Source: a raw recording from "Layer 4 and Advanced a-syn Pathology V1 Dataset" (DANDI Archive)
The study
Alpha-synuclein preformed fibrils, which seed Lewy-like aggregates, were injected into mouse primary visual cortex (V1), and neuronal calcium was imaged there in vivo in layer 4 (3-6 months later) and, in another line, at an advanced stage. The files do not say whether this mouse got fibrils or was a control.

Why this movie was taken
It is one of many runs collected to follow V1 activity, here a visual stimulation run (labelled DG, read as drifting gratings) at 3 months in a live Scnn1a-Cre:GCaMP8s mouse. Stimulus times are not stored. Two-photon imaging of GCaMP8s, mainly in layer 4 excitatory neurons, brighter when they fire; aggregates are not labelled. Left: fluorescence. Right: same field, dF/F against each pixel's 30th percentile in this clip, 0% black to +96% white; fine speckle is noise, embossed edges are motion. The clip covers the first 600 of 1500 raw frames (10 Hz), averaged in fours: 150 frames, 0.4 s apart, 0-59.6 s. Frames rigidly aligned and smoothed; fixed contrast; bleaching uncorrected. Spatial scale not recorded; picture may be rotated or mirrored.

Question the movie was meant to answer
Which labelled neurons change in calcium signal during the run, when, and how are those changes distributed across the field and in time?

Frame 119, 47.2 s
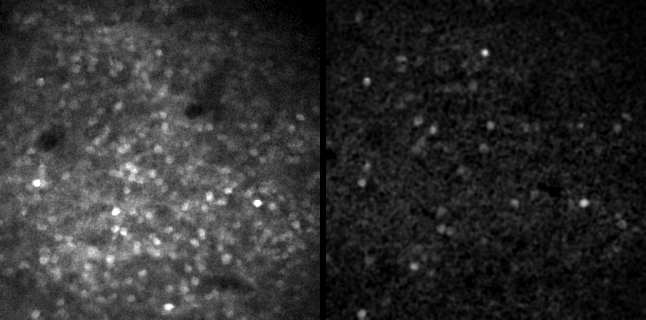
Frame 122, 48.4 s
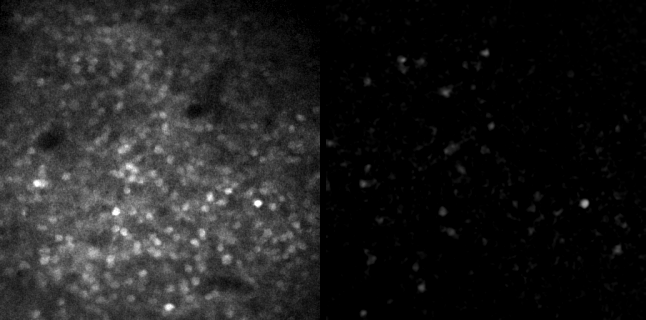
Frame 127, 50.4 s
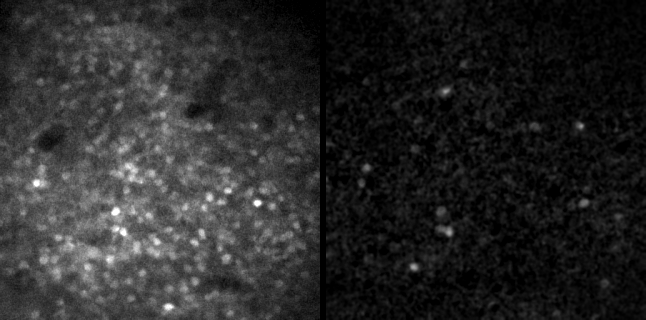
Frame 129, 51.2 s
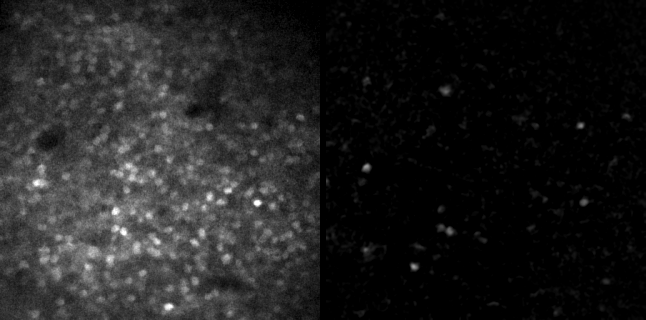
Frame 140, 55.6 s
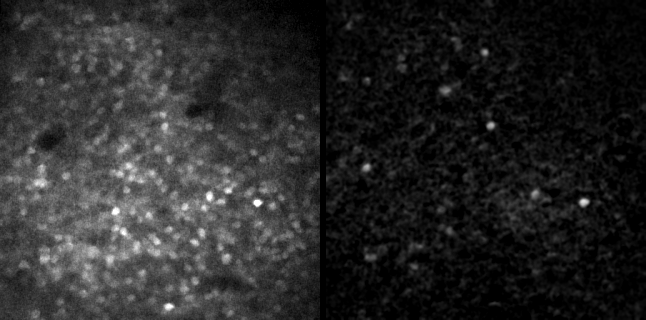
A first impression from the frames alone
The same scattered cells are recruited together three times. Seen: about six or seven cells, separated by quiet neighbours, switch on within one 0.4 s step at 46.0 s. Most rise again near 54.4 and 58.4-58.8 s, in part while neuropil is low. The spacings are about 8.4 and 4.2 s, so they could be repeats on a common cycle. Established: similarly tuned V1 cells connect preferentially in superficial layers. Inference: this may be a co-tuned ensemble or a spontaneous assembly. Membership is not identical and strengths vary. The summary puts their correlation only near the top 5% of random late-active sets.

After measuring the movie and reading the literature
Same scattered cells answer several stimulus cycles
In one minute from one mouse, five scattered visual-cortex neurons out of a group of 13 lit up together three times, 8 and 4 seconds apart, most simply because a repeating 4-second visual stimulus drove them, although the stimulus times are not stored.

What cannot be tested comes first. Stimulus times, directions and running are not stored, the rest of the run is not available, and the same cells could not be found in the sister run. Tuning of the group is therefore inferred.

What is seen is solid. Of 197 cells, 13 jump together at 46.0 s, nine of them in the upper half. Eight respond again at 54 s and six at 58 s. Five of the 13 respond both times, against 2 of the other 184. The group beats activity-matched sets in the same frames (p about 0.002 or less), so general brightening is not the reason. A group defined at 58 s is also raised at 46 and 54 s. The reverse from 54 s is weaker: its 30 cells are not clearly raised at 58 s (p 0.088). The claim should be kept to a core of five cells with a looser fringe.

Processing is unlikely to have made it. Averaging four raw frames blurs time to 0.4 s, so cells joining within one step are not shown to be synchronous more finely than that. All movies were averaged alike, so averaging cannot create a 4 s rhythm in visual runs only. Rigid alignment leaves shifts below half a pixel, and sub-pixel correction changes nothing. The dF/F panel was not used for measurement. The excerpt does limit the result: one minute holds only three strong group events.

The timing points to the screen. Cell activity peaks at a 4 s period in 4 of 4 visual runs, one weakly, and in neither of 2 spontaneous runs. The three events share one phase of that cycle. The group ignores other cycles (0 of 13 cells at 30 and 38 s), as cells with a shared preference would. Against a special role for this group, its phase lock without the 46 s event is no better than random sets (p 0.10), and pooled onset locking in this movie is weak (p 0.047). Neuropil carries part of the rhythm, most clearly in run 16239147 (97 cells fall to 22).

A spontaneous assembly is not excluded: re-recruited groups occur in spontaneous runs too. Nor is a late change in arousal. Nothing bears on fibrils.

The nearest paper opened, PMC8376248, already describes recurring grating-evoked and spontaneous ensembles in mouse visual cortex; intermixed orientation preference (PMC5078743) explains the scatter, and high layer 4 responsiveness (PMC7092962) the recruitment. No source paper was found. The recurrence is real, ordinary and best read as repeated stimulus-driven responses.

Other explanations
1. Spontaneous assembly independent of the stimulus, about 0.1 alone. For: the group is more correlated than matched sets in every segment tested; re-recruitment also occurs in spontaneous runs, e.g. 12 cases in other5. Against: intervals are multiples of 4 s, and that rhythm is absent in 0 of 2 spontaneous runs.
2. Arousal or locomotion, about 0.1 as main cause. For: several members are active mainly late, and field shifts near 54 s suggest movement. Against: no rise at eight other motion frames. Behaviour is not stored, so a gain effect is untested.
3. Tissue shift or focus, <0.03. Survives sub-pixel alignment; compact transients lasting seconds.
4. Neuropil, <0.03 for the group: survives coefficients 0 to 1.1. Neuropil does carry part of the population rhythm.
5. Chance, <0.03: 5/13 against 2/184 respond at both later events.
6. Fibril effect: untestable; injection unknown.

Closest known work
Nearest: PMC8376248 (passages opened): gratings and spontaneous activity recruit recurring ensembles in mouse visual cortex. Same phenomenon; differs in layer 2/3, known stimulus times, weeks of tracking. Left as new here: only that it is seen in a line targeting layer 4, in one minute; that is not a new principle.
PMC11015011 (passages opened): orientation-selective V1 layer 2/3 ensembles with small trial-to-trial variability; stimuli known.
PMC7092962 (passages opened): about 90% of layer 4 neurons respond to gratings and are tuned; not about groups.
PMC5078743 (passages opened): preferred orientations intermixed with weak clustering, layer 4 included; explains the scatter.
PMC5955581 (passages opened): single-trial co-variation of tuned and untuned layer 2/3 cells; explains partial membership.
PMC8643497 (passages opened): fibril-seeded mice, raised whisking-associated correlations in somatosensory cortex; no gratings.
PMC6971207 (not opened; abstract): V1 layer 4 imaging with repeated gratings.

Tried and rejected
Following the cells in run 16239147 and the 6-month run: no alignment (translation only). Fixed direction order: not found; 12 s gave p 0.044 among 12 lags. Group-specific phase lock without 46 s: p 0.10. Within-cell circular shifts as null for the 4 s comb: uninformative, since shifts keep each cell's rhythm (main p 0.505); the spontaneous runs serve as control instead. Defining the group at 54 s did not predict 58 s (p 0.088). Lag multiples of 4 s among re-recruitments were high in main and other6 (R 0.70, 0.86) but not in other2 (0.34), and 0.54 in a spontaneous run with only 3 cases.

